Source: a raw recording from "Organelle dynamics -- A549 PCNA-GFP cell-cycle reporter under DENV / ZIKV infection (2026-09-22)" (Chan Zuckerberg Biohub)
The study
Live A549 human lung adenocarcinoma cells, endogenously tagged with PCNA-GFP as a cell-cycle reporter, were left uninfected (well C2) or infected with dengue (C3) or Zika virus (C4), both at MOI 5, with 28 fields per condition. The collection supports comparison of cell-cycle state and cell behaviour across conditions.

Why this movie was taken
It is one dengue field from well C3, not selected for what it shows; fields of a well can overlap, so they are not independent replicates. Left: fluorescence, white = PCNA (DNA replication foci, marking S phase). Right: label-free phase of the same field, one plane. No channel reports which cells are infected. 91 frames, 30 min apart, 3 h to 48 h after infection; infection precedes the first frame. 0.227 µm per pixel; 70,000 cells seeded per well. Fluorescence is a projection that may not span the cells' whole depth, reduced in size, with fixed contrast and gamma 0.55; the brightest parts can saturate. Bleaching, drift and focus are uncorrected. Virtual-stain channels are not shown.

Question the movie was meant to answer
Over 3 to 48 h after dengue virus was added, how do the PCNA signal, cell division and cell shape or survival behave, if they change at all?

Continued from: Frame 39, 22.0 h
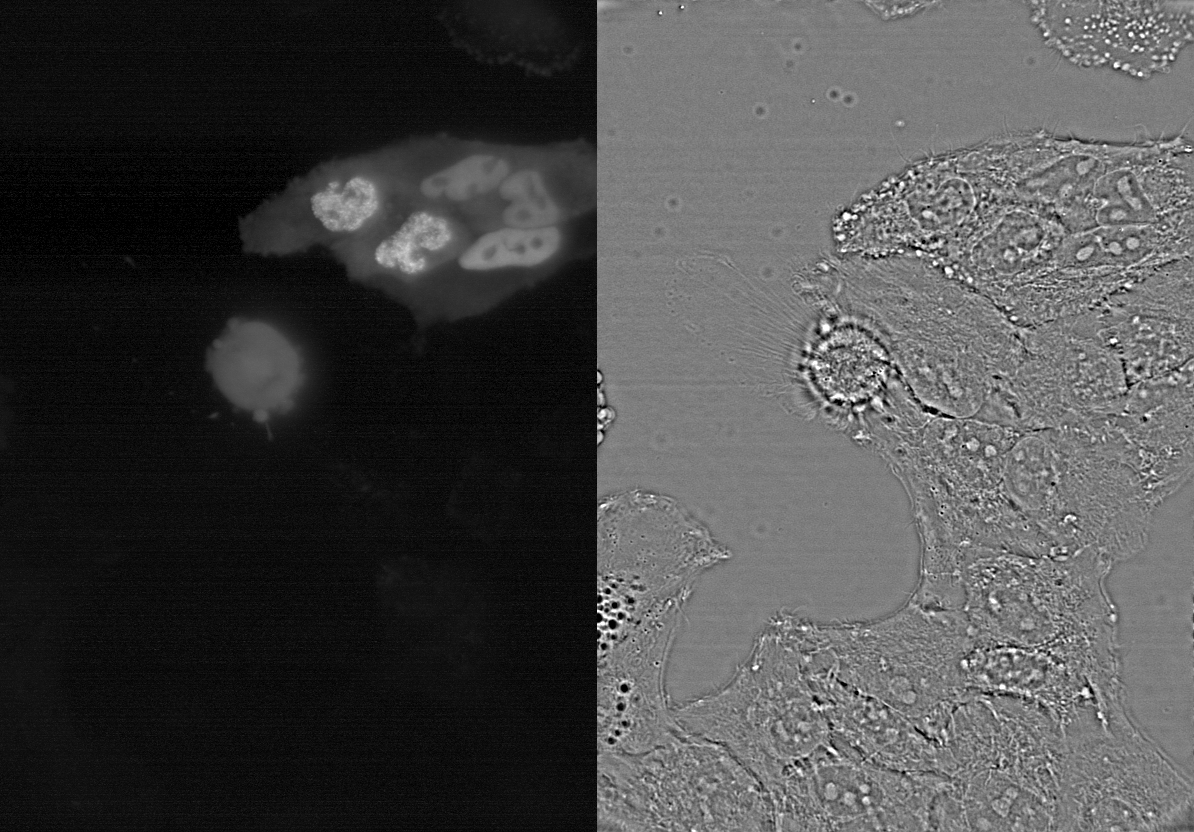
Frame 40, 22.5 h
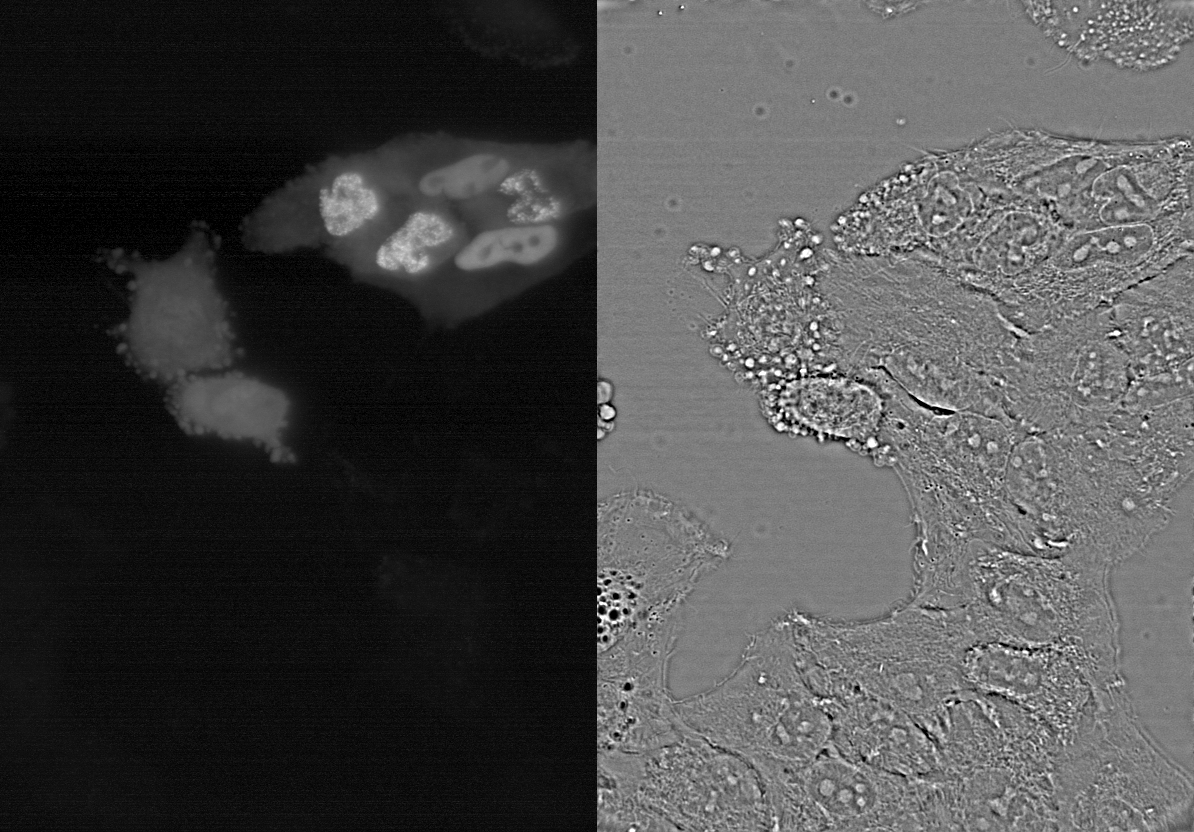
The left flanking cell completes mitosis, splitting into two daughters within 30 min. They already sit apart on the substrate, one flattening and the other still compact, both ringed by blebs like those of the earlier daughters at exit. PCNA still fills each whole cell, so the re-forming nuclei have not yet visibly concentrated it. The compact daughter is probably brighter because it is thicker. Such a fast exit suggests its chromosomes were already aligned at 22.0 h, with the plate viewed face-on.

A third of the four older daughters now enters S phase: its bent nucleus was even at 22.0 h but holds patchy foci around wide gaps at 22.5 h, as origins begin firing. Its G1 lasted about 13 h, against roughly 9 to 10 h in the first two, a spread that could be ordinary cell-to-cell variation. The fourth daughter and the second flanking nucleus remain diffuse. Readable cells are still starting S phase and dividing, though their infection status is unknown.

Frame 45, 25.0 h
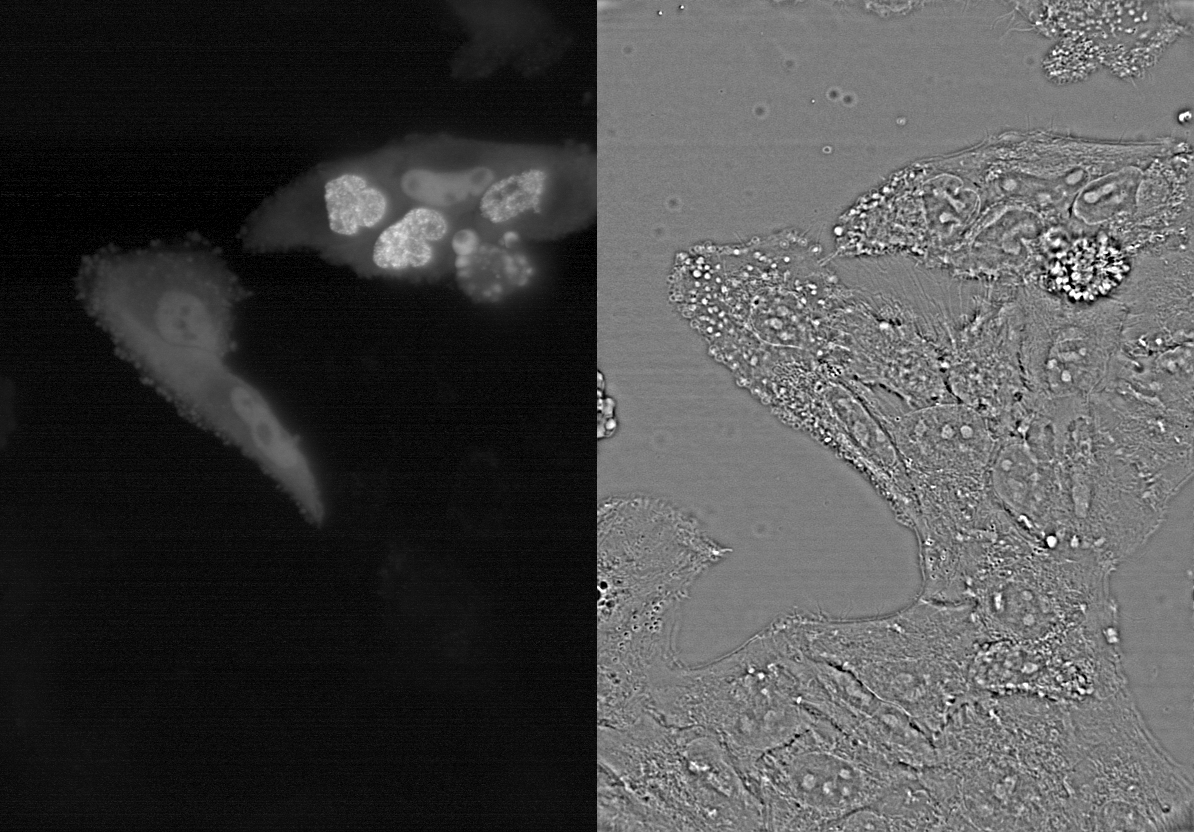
The second flanking cell, whose PCNA stayed diffuse for 20 h without S-phase foci, now dies, probably by apoptosis. It is still spread at 23.0 h, but by 23.5 h the cell has contracted and blebs violently while its nucleus shrinks. The nucleus becomes small, bright and featureless at 24.0 h, consistent with condensation, and by 25.0 h PCNA is scattered through blebs and fragments, with no intact nucleus. Unlike the blebbing daughters at mitotic exit, it neither divides nor respreads. Its long G1 or arrest thus ends in death; dengue-induced stress or unrelated damage could be the cause.

Its neighbours keep cycling. The third older daughter's patchy foci fill more of its nucleus as S phase advances, two others continue replicating, and the fourth stays diffuse. The newest daughters rebuild nuclei within about an hour of division and spread, presumably entering G1, though much PCNA remains cytoplasmic. An unlabelled cell rounds on retraction fibres at 24.5 h and is flat again by 25.0 h, probably after dividing.

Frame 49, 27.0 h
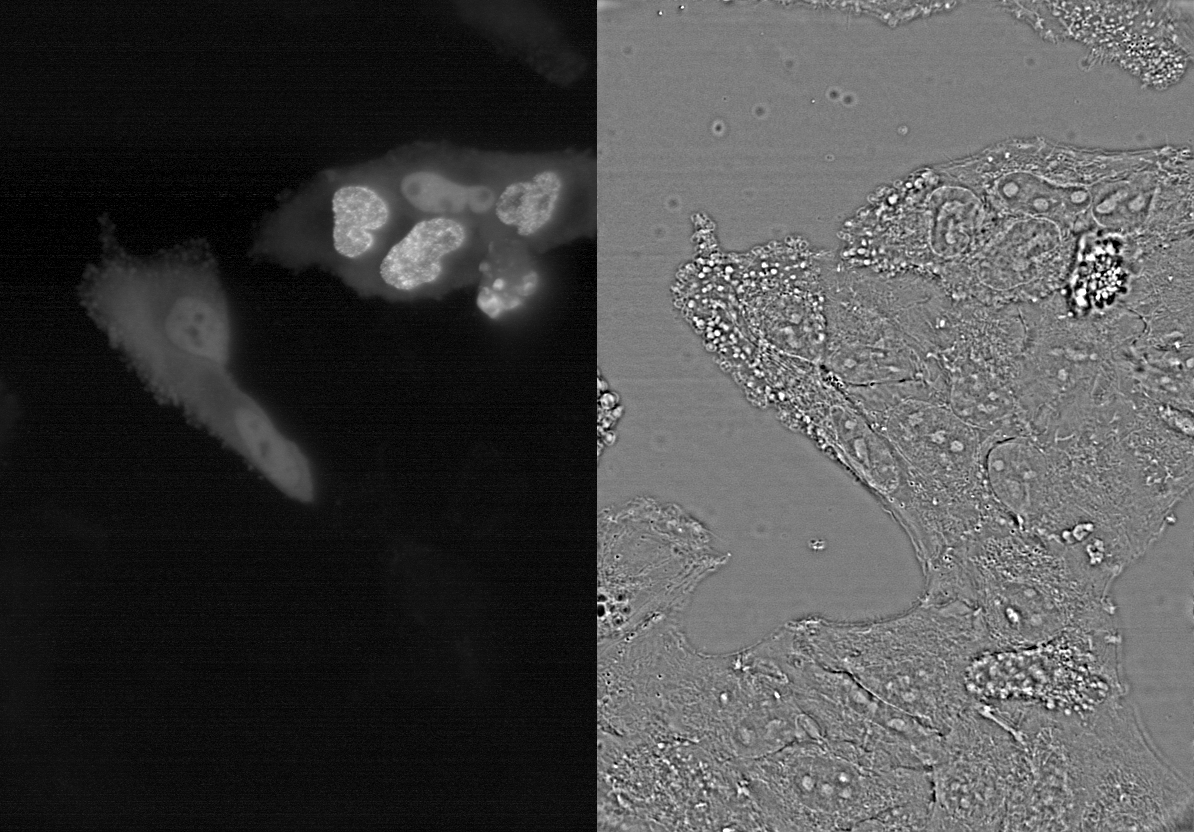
Three of the four older daughters keep replicating their DNA while the dead neighbour breaks down. The first two to enter, about 8 to 9 h into S phase, still hold dense foci with some brighter clumps, so they are probably in mid-S and have not reached the sparse late pattern. The third keeps foci around wide gaps, consistent with its later start. The fourth remains even about 18 h after division. It could be a slow G1 or an arrest, but so far it lacks the contraction that preceded its neighbour's death.

The dead cell's PCNA stays trapped in shifting, tightening fragments, supporting apoptosis. The newest daughters remain without foci, as expected early in G1, and their blebbed edges have not fully smoothed.

Below, an unlabelled cell contracts on retraction fibres at 26.0 h and respreads within an hour, probably dividing. The adjacent granular cell stays compact and becomes more blebbed, perhaps from stress or delayed respreading. None of this identifies infection.

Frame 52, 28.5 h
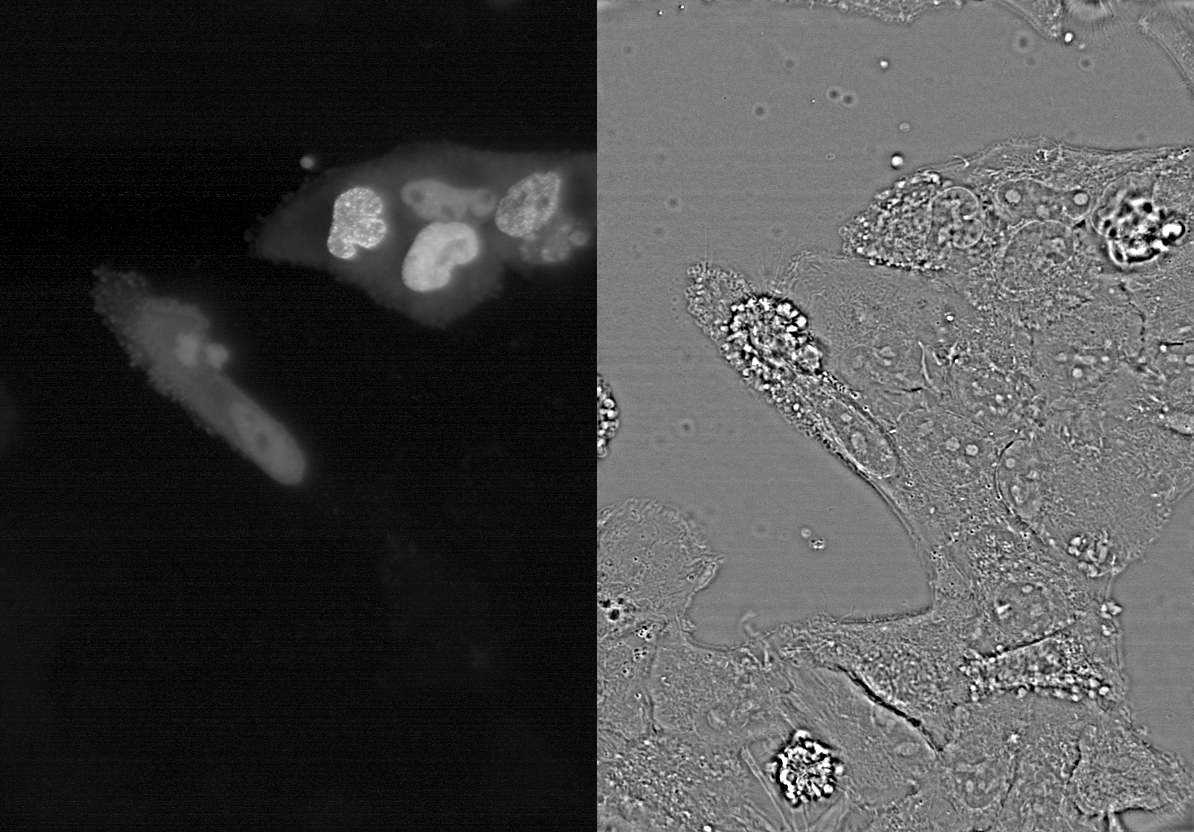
One of the newest daughters, born at 22.5 h, now appears to be dying in early G1, having shown no S-phase foci. Its nucleus still has clear nucleolar gaps at 28.0 h, but by 28.5 h the cell has contracted and blebs heavily, and nuclear PCNA has collapsed into a few compact bodies. This resembles its neighbour's death and suggests apoptosis; its sister keeps an intact nucleus. An unlabelled cell below also blebs violently at 27.5 h and stays a ragged ball, more like dying than mitosis. Dengue-induced stress could link these deaths, but infection is unmarked.

Among the older daughters, the lower nucleus loses its foci between 27.0 and 28.0 h and becomes bright and even, after about 9 h of S phase. It never showed the sparse, coarse late-S clusters that three earlier nuclei here, and nuclei in uninfected fields, pass through before losing foci. So it may have reached G2 early, or its clamps may have come off before replication was complete. Another early starter's foci coarsen toward late S, the third keeps replicating, and the fourth stays diffuse. The first dead cell's PCNA fades, perhaps leaking as its membranes fail.

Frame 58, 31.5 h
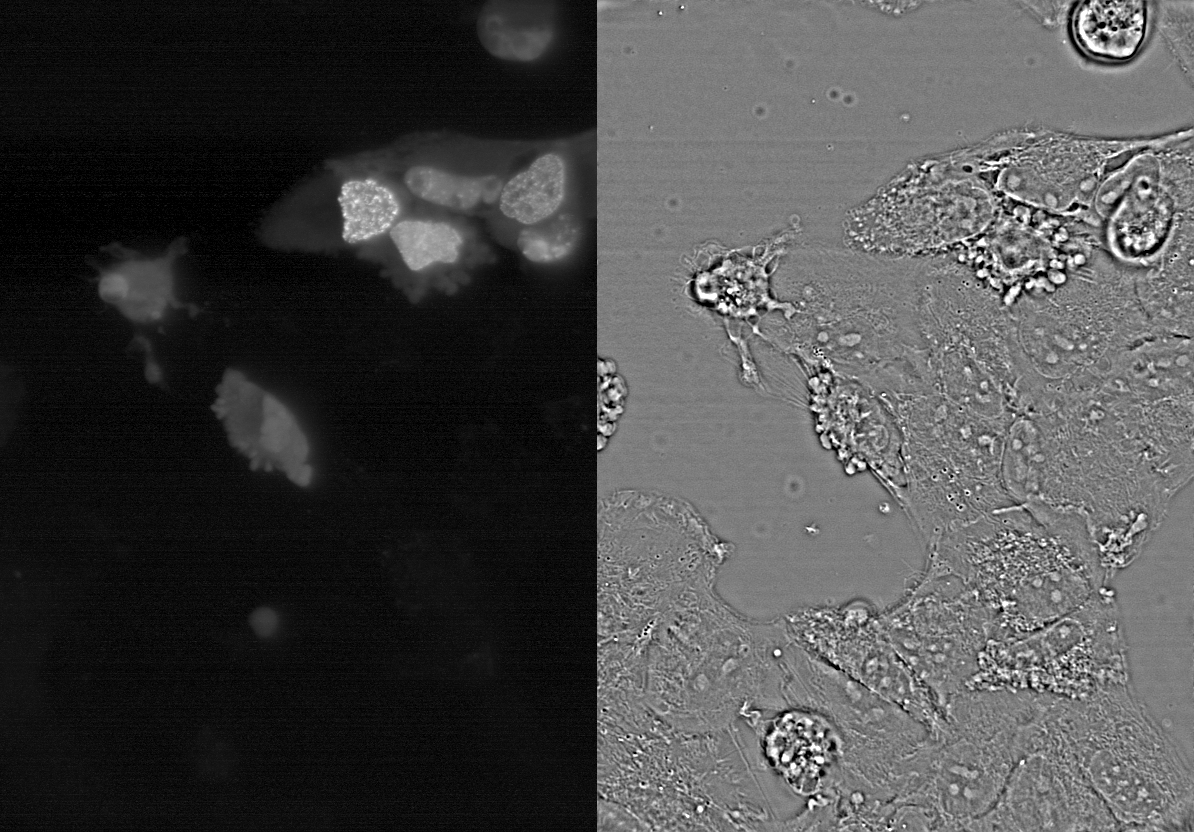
Death now reaches cells at different cell-cycle stages. The second daughter born at 22.5 h, still without S-phase foci, stays spread until 31.0 h, then contracts and blebs heavily by 31.5 h, as its sister did. The sister shrinks to a compact body trailing strands, confirming its collapse.

At 31.5 h the lower older daughter also contracts and blebs while its nucleus shrinks and turns angular; retained nuclear PCNA argues against mitosis. It lost its foci 3.5 h earlier, within the 6 to 7 h an uninfected cell here spends in G2, but faint puncta return along its rim from 30.0 h, hinting at repair or resumed replication before death. The fourth daughter, even until about 28.5 h, also gains sparse bright PCNA puncta, strongest at 31.5 h. Few foci over a large diffuse pool could mean repair or limited origin firing rather than ordinary S phase.

Early apoptosis is likely in both newly blebbing cells, although recovery is not excluded. A PCNA-positive rounded cell at the upper edge may also be dying. Late dengue stress could fit this clustering, but so could shared lineage or imaging damage.

Two older daughters keep replicating, the left one with bright, dense foci, and an unlabelled cell rounds at 29.0 h and respreads by 29.5 h, probably dividing. The first dead cell becomes smooth and rounded, perhaps swelling in secondary necrosis.

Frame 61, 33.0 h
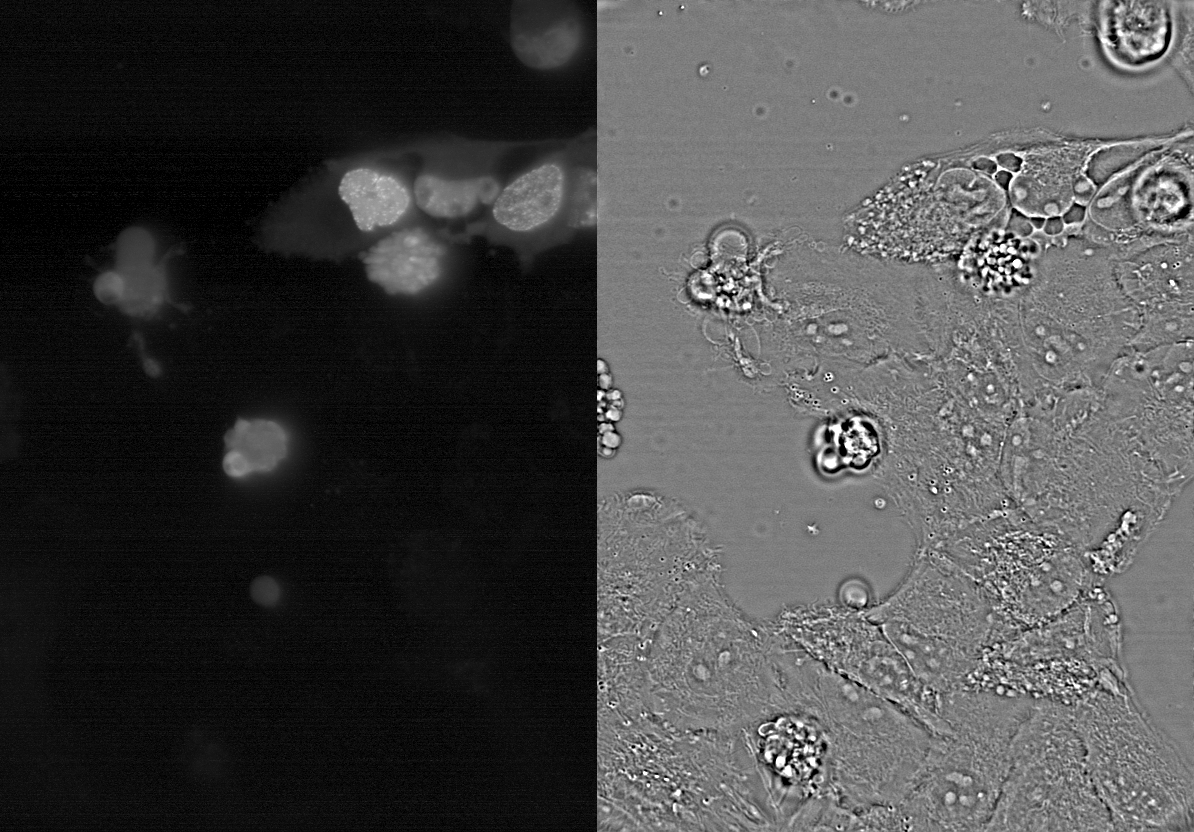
Two cells now complete the collapse that began at 31.5 h, so recovery no longer needs to be left open. In the lower older daughter, PCNA condenses into a bright, smooth ball with small vesicles by 32.0 h, then breaks up among blebs by 32.5 h. The last newest daughter rounds up and loses its nuclear outline by 32.0 h. The speed, blebbing and fragmentation fit apoptosis, with caspase cleavage probably driving cortical contraction and nuclear breakdown. Its sister, already dead, inflates a smooth balloon by 32.5 h, suggesting membrane failure and secondary necrosis.

The left older daughter has replicated for about 15 h. In the last frame its foci weaken over a rising diffuse pool while its neighbours' foci stay sharp, so clamps are probably coming off rather than the field losing focus; one frame cannot show whether replication is ending or only pausing. The third keeps fine foci, and the fourth keeps sparse puncta over a mostly diffuse pool. Gaps crossed by thin strands open among these survivors, probably as the dying neighbour pulled away. Most unlabelled cells stay spread, so death is selective; infection remains unmarked.

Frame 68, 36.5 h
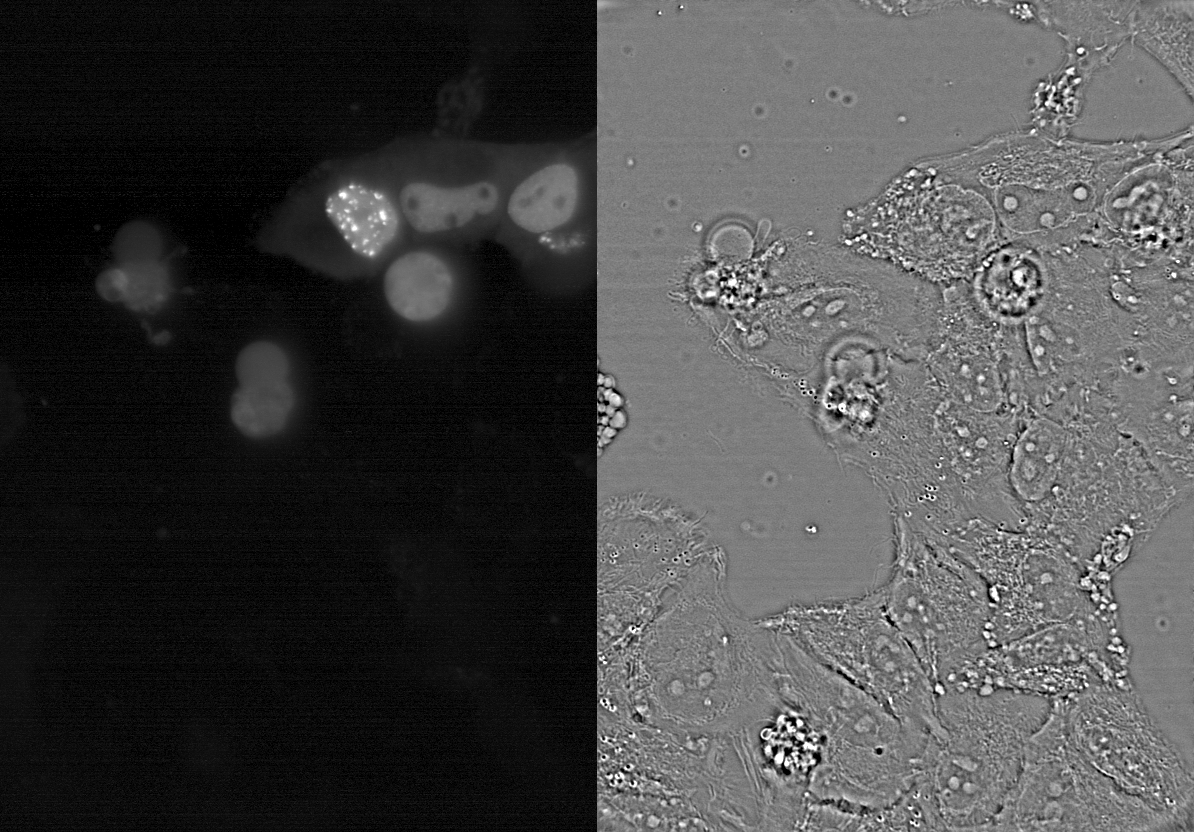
The third older daughter stops replicating: its fine foci persist to 34.5 h, but by 35.0 h its PCNA is even around nucleoli, so clamps have come off after about 12 h. This suggests G2, but no coarse late-S pattern came first. The lower daughter lost its foci in the same way before dying, so premature unloading remains possible.

The left daughter regains its foci by 33.5 h, loses much of their contrast again at 35.0 h, then enters late S, its foci coarsening by 35.5 h into bright, separate clusters. The two lapses were each gone by the next frame, so they look like brief pauses or switches between domains rather than the end of replication. S phase has already lasted about 18 h, long but advancing. The fourth daughter's sparse puncta fade and its nucleus is nearly even by 36.5 h, about 27 h after division and without an ordinary S phase.

The lower dead daughter swells into a smooth sphere by 35.0 h, and the last newest daughter grows a balloon by 36.5 h as its PCNA dims, suggesting secondary necrosis as membranes fail. The survivors close the gaps between them, so they can still spread and adhere. Infection remains unmarked.

